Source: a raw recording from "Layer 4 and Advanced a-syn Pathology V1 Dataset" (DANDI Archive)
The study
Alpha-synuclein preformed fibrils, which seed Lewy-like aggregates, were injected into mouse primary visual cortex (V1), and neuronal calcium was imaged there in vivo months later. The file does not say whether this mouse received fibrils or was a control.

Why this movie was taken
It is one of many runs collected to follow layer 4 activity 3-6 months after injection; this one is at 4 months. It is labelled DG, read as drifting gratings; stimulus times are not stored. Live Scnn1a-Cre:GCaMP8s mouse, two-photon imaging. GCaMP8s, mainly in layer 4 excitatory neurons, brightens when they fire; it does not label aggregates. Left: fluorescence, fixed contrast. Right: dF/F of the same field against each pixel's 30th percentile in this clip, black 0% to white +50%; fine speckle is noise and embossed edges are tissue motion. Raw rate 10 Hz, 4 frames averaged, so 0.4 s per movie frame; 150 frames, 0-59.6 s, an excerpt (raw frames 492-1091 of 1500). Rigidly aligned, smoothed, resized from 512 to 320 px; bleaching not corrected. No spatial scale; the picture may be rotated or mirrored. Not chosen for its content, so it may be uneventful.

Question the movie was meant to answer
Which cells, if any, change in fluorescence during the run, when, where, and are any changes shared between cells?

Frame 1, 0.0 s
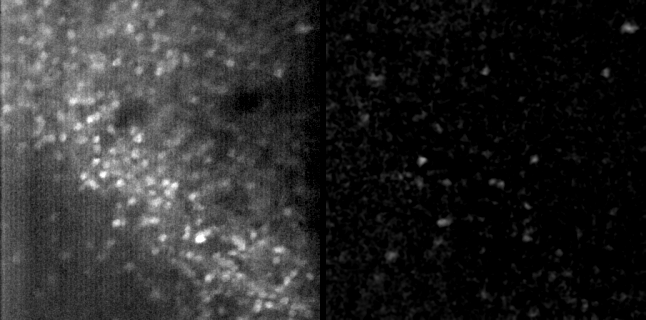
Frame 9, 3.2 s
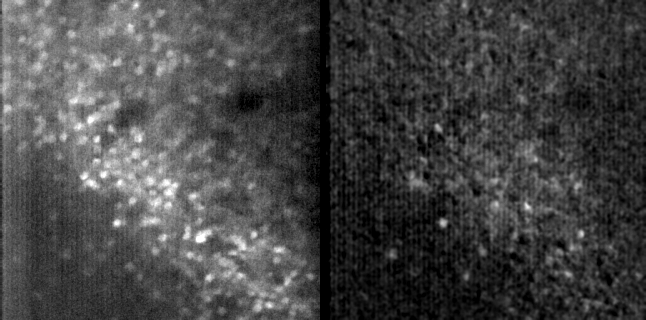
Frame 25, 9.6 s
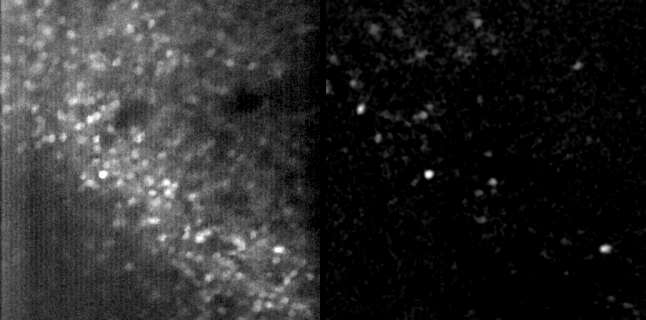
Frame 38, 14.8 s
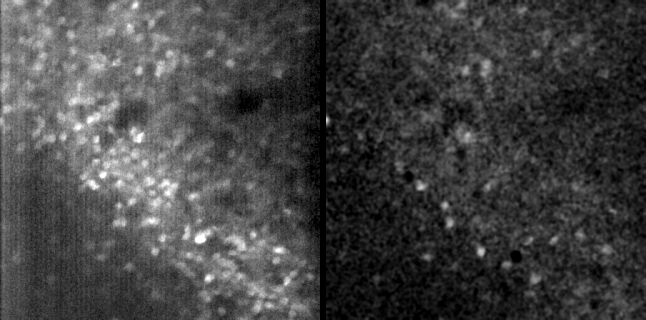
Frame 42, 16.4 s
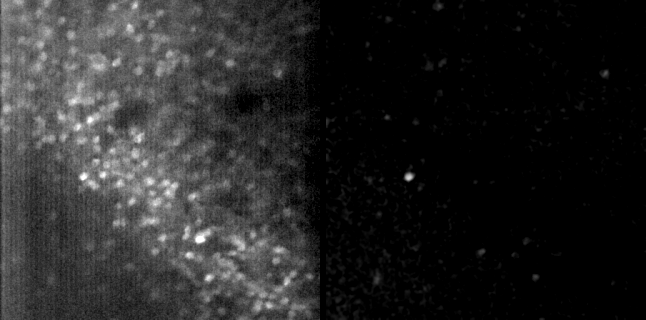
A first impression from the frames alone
Parts of the active cell set seem to return after about 32 s, eight of the 4 s cycles. Seen by matching positions by eye: three cells raised at 0.0 s (corner cell, one of the two adjacent somata, upper far-end pair soma) reappear among the few cells raised at 32.0 s. The sparse-edge soma that peaks at 1.2-2.0 s is bright again at 33.2-34.0 s. The isolated neuron's bursts pair up as 11.6/43.2-44.0 s and 23.6/55.6 s. The lower far-end soma switches on at 16.8 and at 48.4-48.8 s. Its 12, 20, 12 s intervals, unexplained in the notes, fit two events per 32 s cycle. Inference: a fixed-order stimulus set, such as eight gratings of 4 s, would do this; the stimulus log is absent. Misses exist: the soma that is strong at 16.8-19.2 s does not return near 50 s, and the band soma of 9.6 s has no clear match near 41.6 s.

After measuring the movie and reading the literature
Same visual cortex cells partly return after 32 seconds
In this one-minute recording from mouse visual cortex, the mix of cells that light up in each four-second step is partly repeated eight steps later, once, most simply because the same visual patterns were shown twice in the same order.

A stimulus set shown twice in the same order should bring back the same visual cortex cells in the same sequence. The first reader saw hints of this at 32 s. In this one clip, of six movies, the pixels bear it out, but as one partial repeat.

The limits come first. The clip holds 1.9 cycles, so no period is established. None of four other grating runs shows the peak, one of them from the same mouse, though injected repeats show that those runs would miss a modest effect. The spontaneous run, which should lack it, passes my broadest test (p 0.003) because of a hump near 28-32 s; it fails the sharper test (p 0.23). The stimulus log and full recording were unavailable.

What remains is specific. I scored soma onsets in 4 s steps and removed what was common to all cells. Steps eight apart are the most alike (p 0.0005-0.0095 by shuffling steps). With somata chosen from the mean image alone, the peak rises above spacings seven and nine in a way that 0 of 300 shuffles matched. Pairing first-pass with second-pass steps in order beats nearly all of the 720 pairings at every block alignment (p 0.001-0.039). This is a sum over many weak contributors: only 23 of 224 somata pass individually, where 11 would by chance.

The named cells are uneven. The isolated neuron overlays itself after 32 s (r 0.88), though its onsets match 44 s slightly better; the corner cell's onsets match 40 s equally. The sparse-edge and lower far-end somata match partly through slow drift. Both admitted misses are genuine.

Tissue movement, sharpness and brightness do not explain it: regressing them out weakens the peak but leaves spacing eight largest at all alignments. Without my re-registration it is largest at eight of ten. True axial motion cannot be measured. Averaging four frames and a constant baseline cannot create a 32 s recurrence.

The likely cause, untested, is about eight 4 s stimuli shown twice in one order (about 70%). Chance matching of reshuffled passes (15%) and a slow brain-state rhythm (10%) are the main rivals. The nearest known design is PMC9789112: eight directions, sequential, repeated, in layer 2/3. PMC6971207 shuffled eight directions in layer 4. Simple 45-degree stepping is not favoured here, as spacing four is not raised.

Nothing bears on alpha-synuclein, as the mouse's treatment is unknown. The remaining value is methodological: stimulus order may be partly recoverable from activity when times were not deposited.

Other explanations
1. Reshuffled or random order, with two passes matching by chance: about 15%. For: 0 of 4 other grating runs have the peak, and offset 3 leads in mice 1998 and 1087, offset 5 in the sibling run and mouse 1805. Against: in-order pairing p 0.001-0.039 in the main clip.

2. Slow state or arousal fluctuation near 30 s: about 10%. For: the spontaneous run of the same mouse passes the contrast test (p 0.003), with in-order pairing p 0.011-0.24; level traces of some named cells are slow. Against: its hump is broad (sharp-peak p 0.23), the main peak is narrow (0 of 300) and uses onsets.

3. Motion, focus or scan artefact: about 4%. For: nuisance regression and omitting re-registration weaken the peak; quiet ROIs show a little of it. Against: offset 8 stays largest at all phases after regression; neither shift nor sharpness repeats at 32 s. True axial movement cannot be measured in one plane.

4. Internally generated sequence or a fibril effect: about 1%. Not separable here; treatment unknown.

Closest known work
Nearest: PMC9789112 (opened at passages): 4 s gratings of eight directions in sequential order, 5-10 trials each, two-photon imaging of mouse V1. Same: a fixed eight-direction order repeated. Differs: layer 2/3, 10 s grey gaps (14 s steps), Shank3 model. Left as new: nothing biological; only that an apparent order can be read from activity in a file lacking stimulus times.

PMC6971207 (opened at passages): layer 4 Scnn1a-Cre cells, eight directions pseudo-random within blocks, six repeats; shuffled, endoscope, 8 s steps.

PMC7092962 (opened at passages): nearly all layer 4 neurons respond to gratings; mostly 16 directions, long blanks.

PMC8643497 (opened at passages): fibril seeding, somatosensory layer 2/3, whisking, no gratings.

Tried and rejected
- Circular-shift null: keeps each cell's autocorrelation, so invalid; replaced by joint permutation of 4 s blocks.
- Contrast of offset 8 with all others as the sole test: not specific, since the spontaneous run passes it (p 0.003); sharp-peak and order tests added.
- 'Shared by most cells': rejected, 23 of 224 pass alone.
- Cell matching with the sibling run: no common field found (r 0.02).
- Common order across runs at the same raw time: main/sibling r 0.11, p 0.18; main/mouse 1805 r 0.25, p 0.024; mouse 1087/spontaneous r 0.19, p 0.041; six other pairs p 0.65 or more; uncorrected. Not claimed.
- Injected period-8 signal: in the other grating runs 10-20% of cells barely detectable, 40% gives z about 0.5-2.5.
- Sparse-edge soma first snapped to a neighbour; corrected in a check.
- Processing: four-frame averaging sets 0.4 s resolution and the baseline is constant per pixel, so neither can create a 32 s recurrence. The excerpt limits it to one repeat.

